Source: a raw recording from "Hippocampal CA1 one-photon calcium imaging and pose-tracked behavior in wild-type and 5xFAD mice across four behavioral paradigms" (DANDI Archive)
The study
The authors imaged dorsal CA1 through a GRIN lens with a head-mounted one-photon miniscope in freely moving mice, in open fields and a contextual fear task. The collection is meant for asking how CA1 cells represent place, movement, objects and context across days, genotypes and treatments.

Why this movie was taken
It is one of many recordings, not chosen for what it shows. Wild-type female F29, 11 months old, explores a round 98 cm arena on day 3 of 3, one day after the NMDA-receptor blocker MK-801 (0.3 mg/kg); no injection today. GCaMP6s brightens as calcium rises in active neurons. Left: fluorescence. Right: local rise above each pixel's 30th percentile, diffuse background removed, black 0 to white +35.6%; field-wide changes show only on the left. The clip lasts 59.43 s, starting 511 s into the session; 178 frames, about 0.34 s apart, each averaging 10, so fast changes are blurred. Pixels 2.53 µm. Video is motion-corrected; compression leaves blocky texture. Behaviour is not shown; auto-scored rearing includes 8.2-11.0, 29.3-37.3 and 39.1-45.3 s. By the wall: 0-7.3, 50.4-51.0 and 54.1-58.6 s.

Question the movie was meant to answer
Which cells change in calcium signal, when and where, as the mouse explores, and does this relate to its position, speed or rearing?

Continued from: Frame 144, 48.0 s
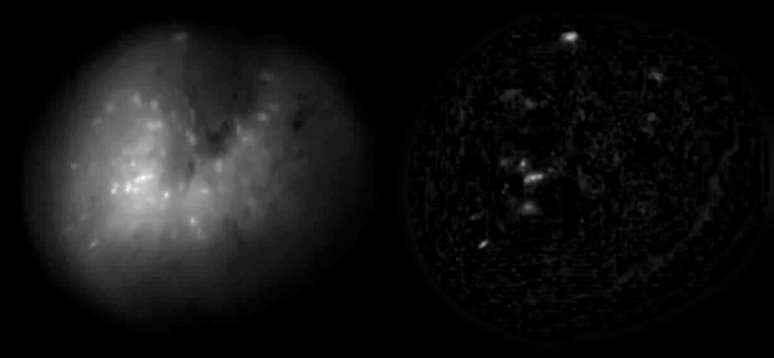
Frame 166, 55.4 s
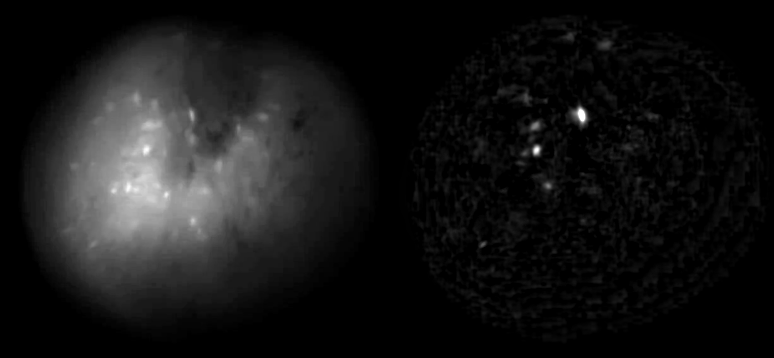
CA1 activity passes from the paired bouts to one strongly firing neuron above the dense cluster, then to another beside the dark region. The inner cluster neuron and its companions fade by 50.4 s and are gone by 51.7 s, while the field-margin cell dims more slowly, so neurons that started together did not stop together. The new neuron switches on between 51.0 and 51.7 s, just after the brief wall visit at 50.4-51.0 s. It peaks near 52.0 s and then declines in raw fluorescence, although it is still clipped at 54.1 s, so its strongest firing was probably a burst of under a second. A neighbour just above it joins by 53.1 s and fades by 55.4 s, when another lights up slightly higher.

Between 54.7 and 55.4 s, after the mouse returns to the wall, a soma beside the dark region brightens abruptly to clipping. It lies some 50 µm from the cell active at the start, but only about 15 µm from the one that lit up at 5.4-5.7 s, also by the wall, so it is probably that neuron or a close neighbour. This would fit a place- or border-related input, but the position along the wall is unknown and the two sites do not match exactly. No rear is listed here.

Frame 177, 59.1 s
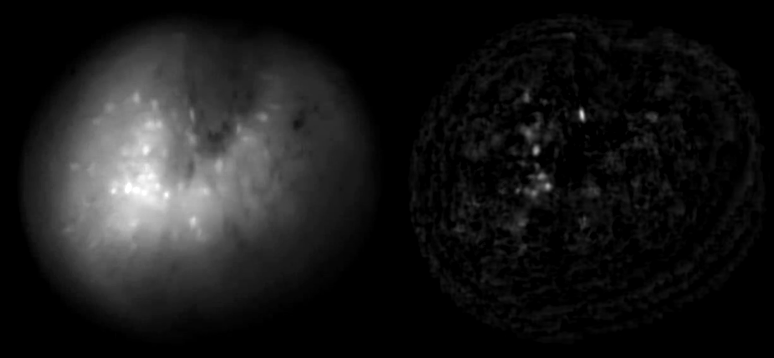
A group of neurons in the dense cluster becomes active together as the mouse comes off the wall and speeds up, while the two strong single-cell bouts wind down. Between 58.4 and 59.1 s several neighbouring cluster somata brighten, along with diffuse signal just above them, and raw fluorescence climbs there and across the rest of the field. Shared excitatory input is likely for the somata; the diffuse rise could be neuropil, deeper cells or a field-wide optical change.

The mouse leaves the wall at 58.6 s, and background also rose around the departure at 7.3 s. However, it starts rising by 58.4 s, before the departure, and a smaller rise by 56.7-57.1 s occurs at the wall, as a rear scored from 56.6 s begins. Speed fits better: the mouse averages 10 cm/s after 58 s and ran at about 8 cm/s around 7.3 s.

The soma beside the dark region shrinks steadily from 55.4 s while the mouse is still by the wall, so wall contact alone does not sustain its firing; a smaller place field remains possible. Its signal persists at 59.1 s, through weak continued spiking or slow clearance. The neuron above the cluster dims more gradually, and its upper neighbour fades by 57.8 s.

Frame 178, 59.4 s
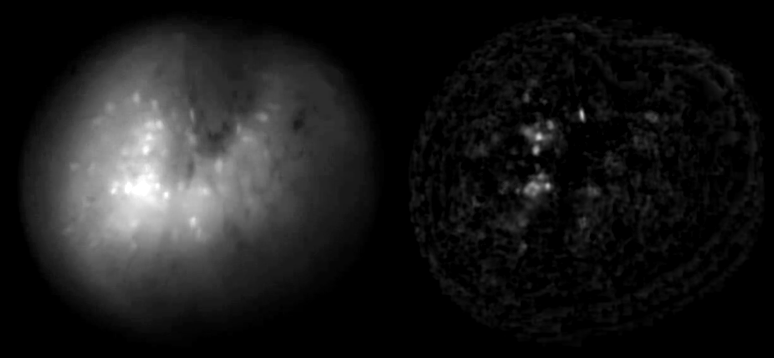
Recruitment spreads from the dense cluster into the upper band, making this the broadest co-activation since 23.8 s. Only diffuse signal was present in the band at 59.1 s; by 59.4 s a compact soma stands out within it and another brightens on its inner side. Spiking has probably begun in cells whose surrounding neuropil or deeper neighbours were already active. Within the cluster, the middle cells strengthen and merge into a broad patch, the inner soma holds steady and the upper one weakens, so its cells do not simply rise together.

Raw fluorescence climbs across the whole field, in proportion at least as much on the dim far side, so the background alone cannot separate neuropil drive from an optical or blood-volume change; only the local somata point clearly to shared excitatory input. The neuron between the groups holds its signal, whereas the soma beside the dark region keeps fading.

The mouse has just left the wall and averages 10 cm/s, the fastest of the clip, and rearing is scored from 59.2 s. The 23.8 s event also came with faster movement, about 7 cm/s, and a scored rear but no wall visit, so departure is not required and movement is the better-supported link. The clip ends before the wave's duration is clear.

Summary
Dorsal CA1 pyramidal neurons, probably the main source of the GCaMP6s signal, encode experience through sparse sets of active cells; in other work, many fire at particular places. Here activity took two forms. Individual neurons switched on abruptly, peaked within about two seconds and usually faded over several more: the cell beside the dark, probably vascular, region from 0 s; the source across it from about 5.7 s; the upper-band neuron from 26.5 s; two well-separated cells from 46.3 s; and a neuron above the dense cluster from about 51.4 s. The outer cluster soma fired longer, from 24.8 s with renewed rises. Over these events ran briefer waves in which several neurons and the diffuse background brightened together, with background peaks near 8, 12, 18, 24, 31, 38, 46 and 59 s. The somata recruited at 23.8 s and 59.4 s were concentrated in the dense cluster and upper band, but the diffuse rise beneath them covered the whole field.

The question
The movie answers this partly. It shows clearly which cells change and when: compare the source across the dark region at 14.1 s, the outer cluster soma at 25.9 s, the upper-band group at 41.3 s and the cluster with upper band at 59.4 s. Speed has the clearest relation. Averaged over 2 s, background fluorescence follows recorded speed (correlation about 0.7 after removing the slow decline), and the two broadest recruitments came at about 7 and 10 cm/s. It is not a complete account, since rises near 18 and 46 s came at about 2 cm/s. Rearing shows no consistent relation: across nine scored bouts, background rose after some onsets and fell after others. Single cells matched individual bouts, at 8.1-8.7 s and 26.5 s, but not reliably. The wall also fails as a simple explanation, since the 23.8 s event was away from it. Place tuning cannot be judged, because only arena zone, not exact position, is known.

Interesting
First, the source across the dark region looks active for some 20 s only because the display clips. Its raw signal peaks near 7.1 s and then decays smoothly, with a time constant of about 13 s and no renewed rise, through two rears and the open arena. GCaMP6s releases calcium in about a second or less (PMC5138832, at 20 °C), so calcium probably stays raised through dwindling firing or slow clearance. I am confident of the decay, not of its cause. Full-rate, unclipped traces compared with pre-MK-801 days, and nuclear filling as a check on overexpression, would help.

Second, the field-wide rises follow speed. In other work, firing rates of CA1 place cells rise with running speed (PMC6029848), so neuropil and deep-cell calcium may explain this, but blood volume, focus or light scatter could also change with movement. My confidence is high for the correlation in this one-minute clip and low for its cause. A calcium-independent reference wavelength, full-session speed and simultaneous LFP would test it.

Third, the area beside the dark region, strongly active near the first and last wall periods, holds several neurons. The cell at 0-2.4 s, the one at 5.7 s and the one at 17.1 s are different; the event at 37.6 s lies within about 9 µm of the third and that at 55.4 s about 15 µm from the second. The second and the 55.4 s event both occurred by the wall, so a shared place or border input is possible; confidence is low. Registering these cells and mapping them against tracked position would test this.

